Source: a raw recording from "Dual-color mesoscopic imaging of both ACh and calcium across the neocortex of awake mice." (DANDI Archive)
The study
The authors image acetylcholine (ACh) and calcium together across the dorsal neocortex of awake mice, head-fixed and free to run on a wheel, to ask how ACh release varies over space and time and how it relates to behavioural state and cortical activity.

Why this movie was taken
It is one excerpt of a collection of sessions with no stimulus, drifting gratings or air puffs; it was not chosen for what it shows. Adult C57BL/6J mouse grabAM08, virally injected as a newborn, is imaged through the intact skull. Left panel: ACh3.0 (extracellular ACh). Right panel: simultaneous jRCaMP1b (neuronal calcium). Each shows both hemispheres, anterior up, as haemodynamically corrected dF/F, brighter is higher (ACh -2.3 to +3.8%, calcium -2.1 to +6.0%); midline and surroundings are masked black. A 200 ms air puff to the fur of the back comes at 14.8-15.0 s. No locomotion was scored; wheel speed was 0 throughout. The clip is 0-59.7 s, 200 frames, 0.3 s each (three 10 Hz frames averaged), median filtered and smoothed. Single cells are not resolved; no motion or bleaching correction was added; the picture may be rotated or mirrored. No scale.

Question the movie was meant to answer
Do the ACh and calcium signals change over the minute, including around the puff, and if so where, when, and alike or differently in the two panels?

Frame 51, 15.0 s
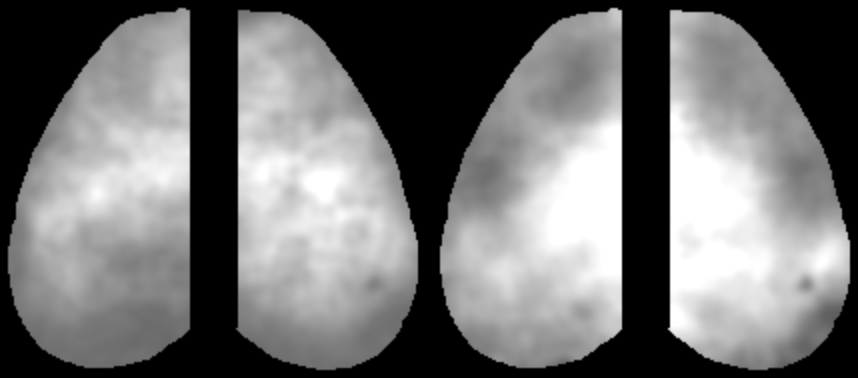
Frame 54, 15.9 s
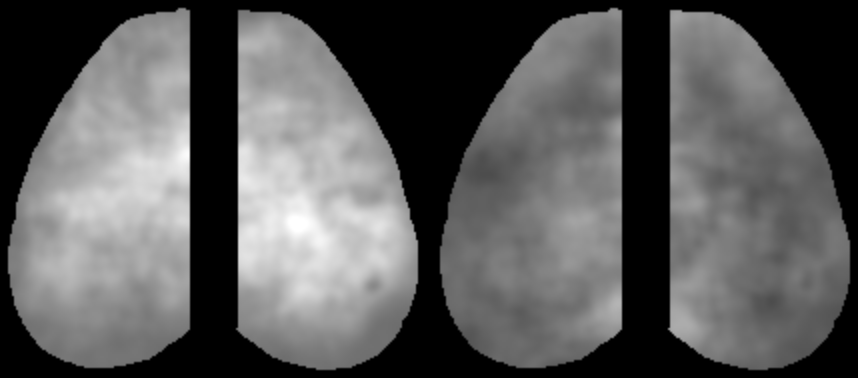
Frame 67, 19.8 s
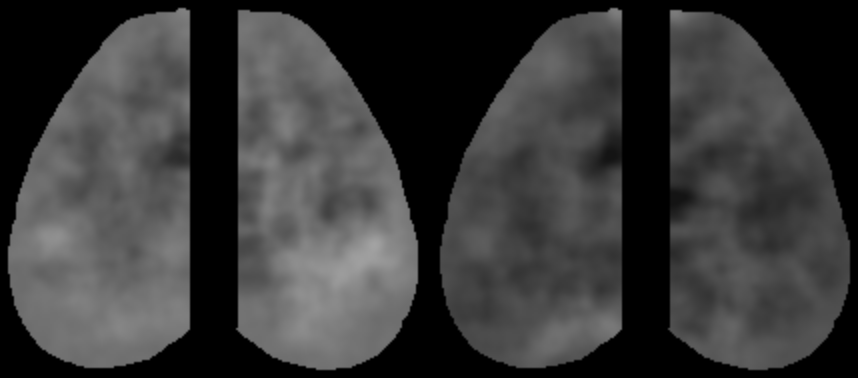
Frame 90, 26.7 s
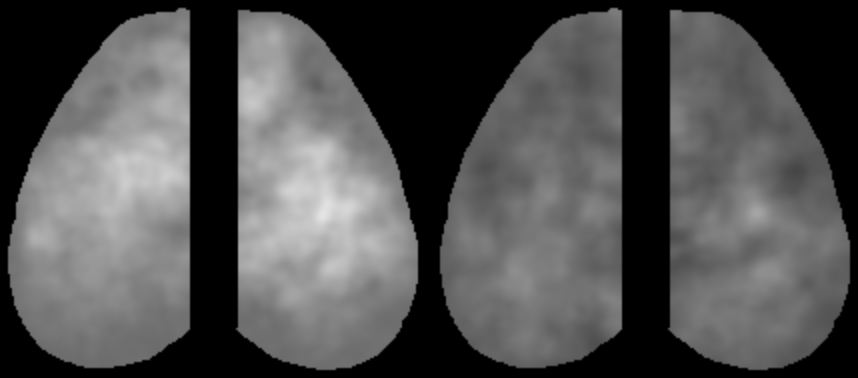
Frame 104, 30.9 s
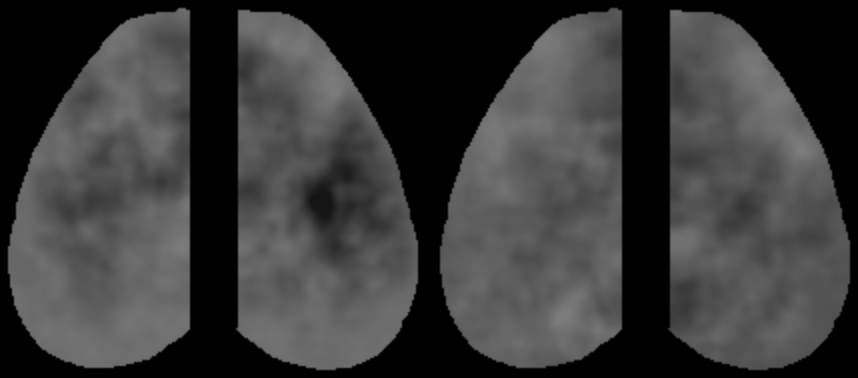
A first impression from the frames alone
Retrosplenial firing is left in opposite states after the puff and after spontaneous events of similar size. Seen: after the puff, the extreme posteromedial edge stays bright on both sides at 15.9, 16.8 and 18.6 s, seconds after the rest of the cortex is back near baseline, with no matching bright edge in ACh. After the spontaneous events, posteromedial cortex is instead among the deepest lows (37.5 s mainly on one side, 54.3 and 56.4 s on both). Inference: a salient touch may leave lasting retrosplenial activity, such as orienting or encoding, whereas internally generated bouts end by silencing it. This sign difference could separate evoked from spontaneous events better than peak size does. Caution: the bright edge and the later lows overlap only roughly, and large venous sinuses lie nearby.

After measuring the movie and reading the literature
Bright rear-midline edge is not specific to touch
After an air puff, a small strip at the rear inner edge of the mouse cortex stays bright for seconds, but it does so clearly in only one of three puff movies and also after some unprompted bursts and running bouts, so it does not mark a touch; it loosely follows pupil size, and blood flow could still cause it.

What cannot be tested comes first: without the raw and 395 nm channels, an atlas-registered mask and repeated matched puffs, this movie cannot tell neurons from blood vessels or settle a cause.

The first reader saw something real. After the puff a bilateral arc at the posteromedial edge of the calcium panel stays bright for seconds, with no matching ACh arc. Corner calcium is 2.19% above the pre-puff level at 16.2-19.5 s, against 0.13% in the retrosplenial strip just anterior and in the rest. It is not a general rim effect. Retrosplenial dips after 37.2, 54.0 and 55.8 s are also real, three of three.

The contrast between them does not hold as stated. The bright arc and most of the lows are different places, and the strip that dips is not left high by the puff. Within the corner the puff does stand apart in this movie, which favours the first reader, but that is one puff, and the events were not matched in duration.

Other movies narrow the claim. A clear corner excess follows the puff in one of three puff movies; a second is weak and the third, with running, shows none distinct. Without a puff, a burst at 48.3 s in another mouse (rec_16120106) leaves the same bright corner, stronger than that mouse's own puff, and both running bouts in the same mouse as here do so too. Over six movies the corner is above the rest after 33 of 80 non-puff peaks. The elevation is therefore not specific to touch.

Arousal is a plausible link but not a rule. Corner excess follows pupil area in five of six movies, each the best of 20 circular shifts, and not in the sixth. It is positive in 12 of 20 peaks with a rising pupil and 21 of 60 without. Two pupil-rise bursts in this very movie, 51.9 and 54.0 s, have a negative corner. I give arousal or movement state about 60%.

Averaging and smoothing could blur the arc but not create a lasting bilateral rise; the upstream haemodynamic correction could. The red signal is corrected with a violet-excited green reference, and GFP controls elsewhere show event-locked vascular signals with suspected sinus involvement. Locomotion-modulated retrosplenial neurons are the nearest neuronal precedent.

Left as new is only the narrow caudal location and its persistence. A bright corner beside a dark retrosplenial strip was seen in 9 of 80 non-puff peaks, so it is no general rule. The source paper could not be read.

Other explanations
Tests needed but not possible here: raw 575 nm and 395 nm channels, atlas registration, face movement, many matched puffs.
1. Residual haemodynamics at the venous confluence (about 45%; compatible with the state account). For: arc near the posterior rim, excess highest about 2 s after the puff, slow decay; the red channel is corrected with a 395 nm green-emission reference. Against: fast compact focus at the same corner; still +1.17 of +1.69 more than 10 px inside the mask; more blood alone would darken the image, so over-correction or constriction is needed.
2. Neuronal activity in caudal RSC or medial visual cortex linked to state (about 40%). For: fast component, bilateral, present in both running bouts. Against: narrow, at the rim, no independent confirmation.
3. Touch-specific RSC encoding, silenced after internal bouts (about 5-7%). For: the puff is the strongest corner event of the main movie. Against: puff-free cases, 1 of 3 puffs, RSC strip not left high.
4. Light from tectum at the posterior gap (about 5-10%). Untested.
5. Rim, motion or display artefact (about 5%). A general rim effect is contradicted by the lateral rim control (-0.15 while the corner is +1.69). No motion estimate was made.

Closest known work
Nearest opened: PMC7438634 (passages): in darkness RSC neurons are more locomotion-modulated than V1 neurons. Same: RSC region linked to behavioural state. Differs: two-photon, no puffs, not the caudal rim.
PMC12119086 (opened, passages): GFP controls show apparent event-locked signals at locomotion onset; the authors suspect the superior sagittal sinus contributes in ACC; isosbestic correction is hard to implement accurately. Same: midline event-locked signal that may be vascular. Differs: GFP, two-photon, V1/ACC.
PMC7713412 (opened, passages): blood flow surges in RSC and other regions after running in rats, delays 0.8-1.6 s. Differs: ultrasound, rat.
PMC13313688 (opened, passages): RSC first dorsal area to show context discrimination to whisker touch. Differs: trained task.
PMC10238096 (opened, passages): cholinergic and noradrenergic axons track pupil and movement; cites Lohani 2022. Differs: axons.
PMC9876570 (abstract opening only): deactivation in agranular RSC around awake ripples; a lead only.
Left as new: only the narrow caudal location and its few-second persistence, cause unknown.

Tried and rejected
Region drawn from the post-puff map itself (circular; replaced by fixed boxes). First corner box in rec_16120106 was misplaced (mask edge found at row 292; rho 0.16), corrected box 0.72; the box was moved after seeing the first result, though all six movies then used the same coordinates. Matching by peak size (durations differ). Slow/fast seed maps to separate vessel from neuron (inconclusive). Rim artefact: inner-corner and lateral-rim controls, circular shifts and an all-event count. In that count the 55.8 s event was excluded, as its window ran past the clip end. Raw/reference comparison and motion estimate: not done.
Averaging or excerpting: the display averages 0.3 s, median filters and smooths by 2 px, and could blur the arc or spread rim values a few pixels, but cannot create a multi-second bilateral rise. The authors' haemodynamic correction could have produced it, untested. One 60 s excerpt holds one puff, so trial variability could by itself give the puff-versus-spontaneous difference.

